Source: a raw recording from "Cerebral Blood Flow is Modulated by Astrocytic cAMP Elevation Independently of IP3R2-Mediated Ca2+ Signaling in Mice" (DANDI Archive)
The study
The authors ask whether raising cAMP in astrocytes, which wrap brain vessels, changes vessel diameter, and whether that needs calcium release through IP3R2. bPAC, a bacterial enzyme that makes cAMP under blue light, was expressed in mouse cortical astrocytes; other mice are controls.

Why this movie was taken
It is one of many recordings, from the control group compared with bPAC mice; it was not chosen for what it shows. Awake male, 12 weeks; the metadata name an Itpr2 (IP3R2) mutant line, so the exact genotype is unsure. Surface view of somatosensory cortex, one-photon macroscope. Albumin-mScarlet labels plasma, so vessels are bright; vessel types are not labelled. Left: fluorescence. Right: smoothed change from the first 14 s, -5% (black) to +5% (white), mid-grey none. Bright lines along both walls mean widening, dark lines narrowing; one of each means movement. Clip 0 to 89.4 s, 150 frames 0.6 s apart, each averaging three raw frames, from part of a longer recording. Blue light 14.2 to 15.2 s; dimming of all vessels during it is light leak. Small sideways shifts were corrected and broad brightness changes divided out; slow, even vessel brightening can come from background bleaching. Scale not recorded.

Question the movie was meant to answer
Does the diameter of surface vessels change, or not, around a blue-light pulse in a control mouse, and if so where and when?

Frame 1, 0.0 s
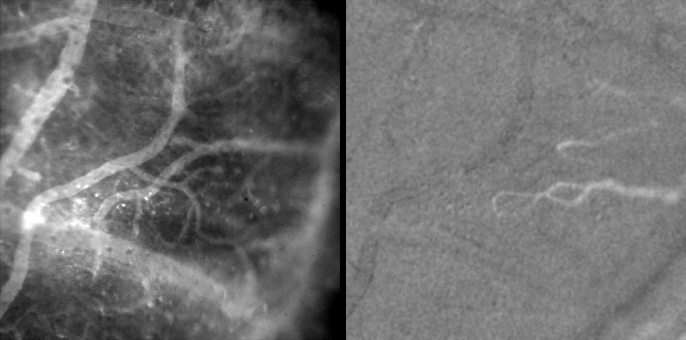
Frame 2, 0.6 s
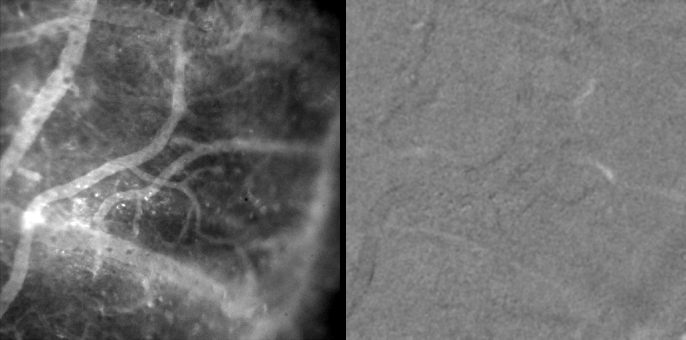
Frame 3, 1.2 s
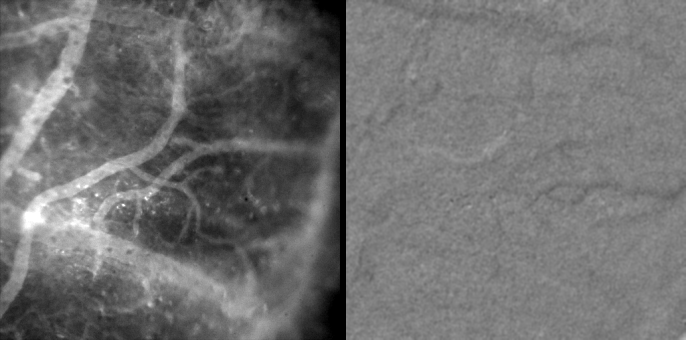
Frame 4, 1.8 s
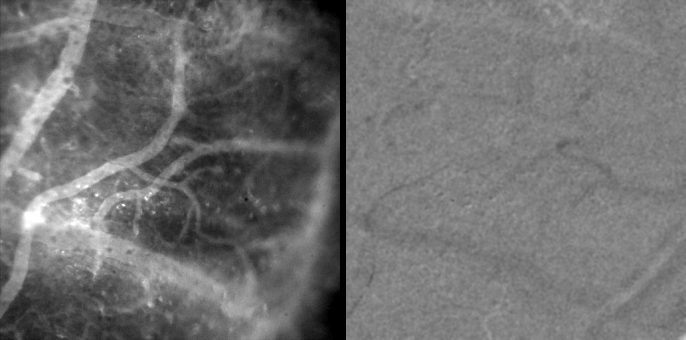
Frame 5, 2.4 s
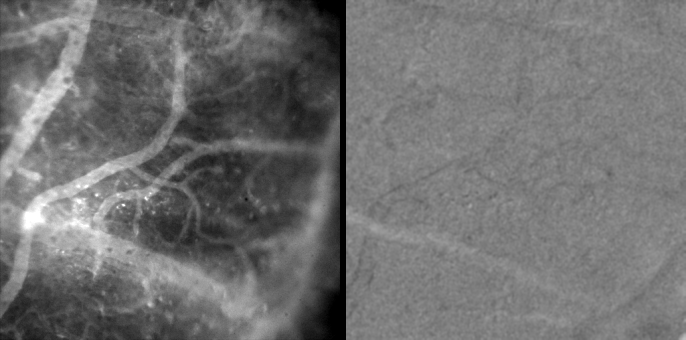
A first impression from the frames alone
Plasma-rich bursts in the looping venules often recur about every 2.4 s, in runs separated by gaps. Seen: fillings logged at 9.0 and 11.4 s; near 18.6, 21.0, 22.8, 25.2 and 27.6 s; at 51.0, 53.4, 55.8 and 57.6 s; and at 70.8, 73.2, 75.6 and 78.0 s. Most intervals within a run are close to 2.4 s. Between fillings the loops return almost to baseline within a frame or two (47.4 bright, 48.0 empty; 63.0 bright, 63.6 empty). Runs are separated by silences such as about 63.6-70 s and after about 79 s. Established: uneven red-cell splitting at branch points can make haematocrit in microvascular networks fluctuate, and theory allows self-sustained oscillation. Inference: an upstream bifurcation may be switching at a preferred period, rather than red cells arriving at random. This goes beyond the earlier statement that filling is intermittent. Caution: breathing or another faster rhythm sampled every 0.6 s could alias to this period, and the contact sheets are themselves spaced near 2.4 s.

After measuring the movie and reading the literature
Runs of red-cell-poor pulses in mouse cortical vessels
In one recording of an awake mouse, a small looping vessel network at the brain surface repeatedly brightened, probably with red-cell-poor blood, usually about every 2.4 seconds, although an undersampled faster rhythm is not excluded.

The test that would decide this, the raw 5 Hz frames with a breathing record, could not be run, and one simulation came out against me: narrow breathing-related pulses near 2.1 Hz, averaged three frames at a time, can reproduce the slow rhythm and its waveform. The averaging could therefore have produced the period. What argues against it is size. Averaging keeps only about a tenth to a quarter of such a signal, so the true modulation would have to exceed the stem's whole visible contrast. That is a rough estimate, and I give aliasing about 0.2.

At the sampling available, the first reader's observation stands. Plasma is labelled, so bright blood is probably poor in red cells. A fine looping network fills, drains rightward into its stem and trunk over about half a second, and empties. I found 25 pulses in the right loop. Of 24 intervals, 12 are exactly 2.4 s and 19 are shorter than 3.6 s. Autocorrelation at 2.4 s is about 0.4 in loops and stem, repeats in both halves, and exceeds all permutations and simulated random trains with a dead time. However, the stem's interval count alone does not beat the longer dead time, phase is not kept across pauses, and some pauses contain weak pulses.

The cause is untested. The reader proposed one switching branch point. Part of the pattern is shared: 15, 13, 12 and 10 of the 25 loop pulses are matched in a hook-shaped vessel, upper-right vessels, a bottom-edge vessel and a small left vessel, against about seven by chance. The hook and upper-right vessels appear to feed the same drainage. Four other regions, including the arteriole and a large vessel, do not match by count. Even the matching vessels have little or no 2.4 s autocorrelation of their own. So neither a switch just above the loops nor a rhythm of the whole field fits well; a partly shared supply is my preferred inference.

Arteriole dilation did not gate the runs and image shifts did not follow the pulses.

None of five other movies clearly shows the rhythm, but my injected control worked well in only three. Any claim is confined to one field in one mouse.

The record does not mention it; the paper was unavailable. The nearest work I opened, PMC9270315, predicts self-sustained haematocrit oscillations in networks with connecting vessels and cites earlier observations. What remains new is the apparent short interval in one cortical-surface network, with its driver unknown.

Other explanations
1. Aliased breathing, about 0.2. For: simulated trains of narrow pulses at 2.08 Hz with 5-8% cycle jitter reproduce both autocorrelation and skewness (both criteria met in 69-100% of simulations), so neither waveform nor irregularity excludes it. Against: broader 2.08 Hz pulses met both in 0-0.7% and every 2.92 Hz case in 0%; only about 10-23% of true amplitude survives averaging, so 2-3% pulses need roughly 10-30% real modulation, while stem intensity is only about 3% above tissue between pulses and 5% during them. Out-of-focus light makes that estimate rough, and one ring measure puts the stem near zero contrast.
2. Slow systemic, thoracic or behavioural rhythm, about 0.25. For: matched pulses in four other regions. Against: four others, including arteriole and large vessel, do not match by counts; image shift is uncorrelated.
3. Random arrivals with dead time, about 0.05: rejected by autocorrelation in loops and stem, but not by the stem interval count.
4. Local self-oscillating bifurcation, about 0.2 including a shared upstream one: theory allows it; flow and haematocrit upstream were not seen.
5. Arteriole dilation gating runs: not supported, p at least 0.15 at all lags.
6. Motion, focus, light leak, about 0.02: shift SD about 0.04 px or less, uncorrelated; most pulses are far from 14.2-15.2 s.

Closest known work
PMC9270315 (opened, passages), the nearest: theory in which haematocrit splitting and a redundant vessel give self-sustained oscillations; it cites oscillations in vitro (Forouzan 2012) and in vivo (Kimura 1996, tumour vessels), which I did not open. Same: oscillating haematocrit in networks with connecting vessels. Different: nondimensional model; no cortical recording.
PMC6750893 (opened, passages): mouse cortex in vivo and simulations; notes fluctuations from red-cell distribution and that temporal knowledge is limited; its analysis is time-averaged.
PMC10487464 (opened, passages): same plasma label through thinned skull in awake mice; the passages read concern arteriole diameter.
PMC2033835 (abstract only): red-cell flux changes over minutes in tumours.
Left as new: an apparent 2.4 s interval in runs in one cortical-surface network of one mouse, with partial matching in neighbouring vessels.

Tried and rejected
A clock running through gaps. Arteriole gating. Motion. Excluding aliasing by jitter or waveform: failed. Band-limited coherence as proof of field-wide synchrony: dropped, because it also passed for the arteriole (0.54) and lower branch (0.63), whose pulse counts do not match; event counts replace it. Scripts 21 and 35 stopped on printing errors and the unfinished parts were rerun. Last two searches refused, limit reached.

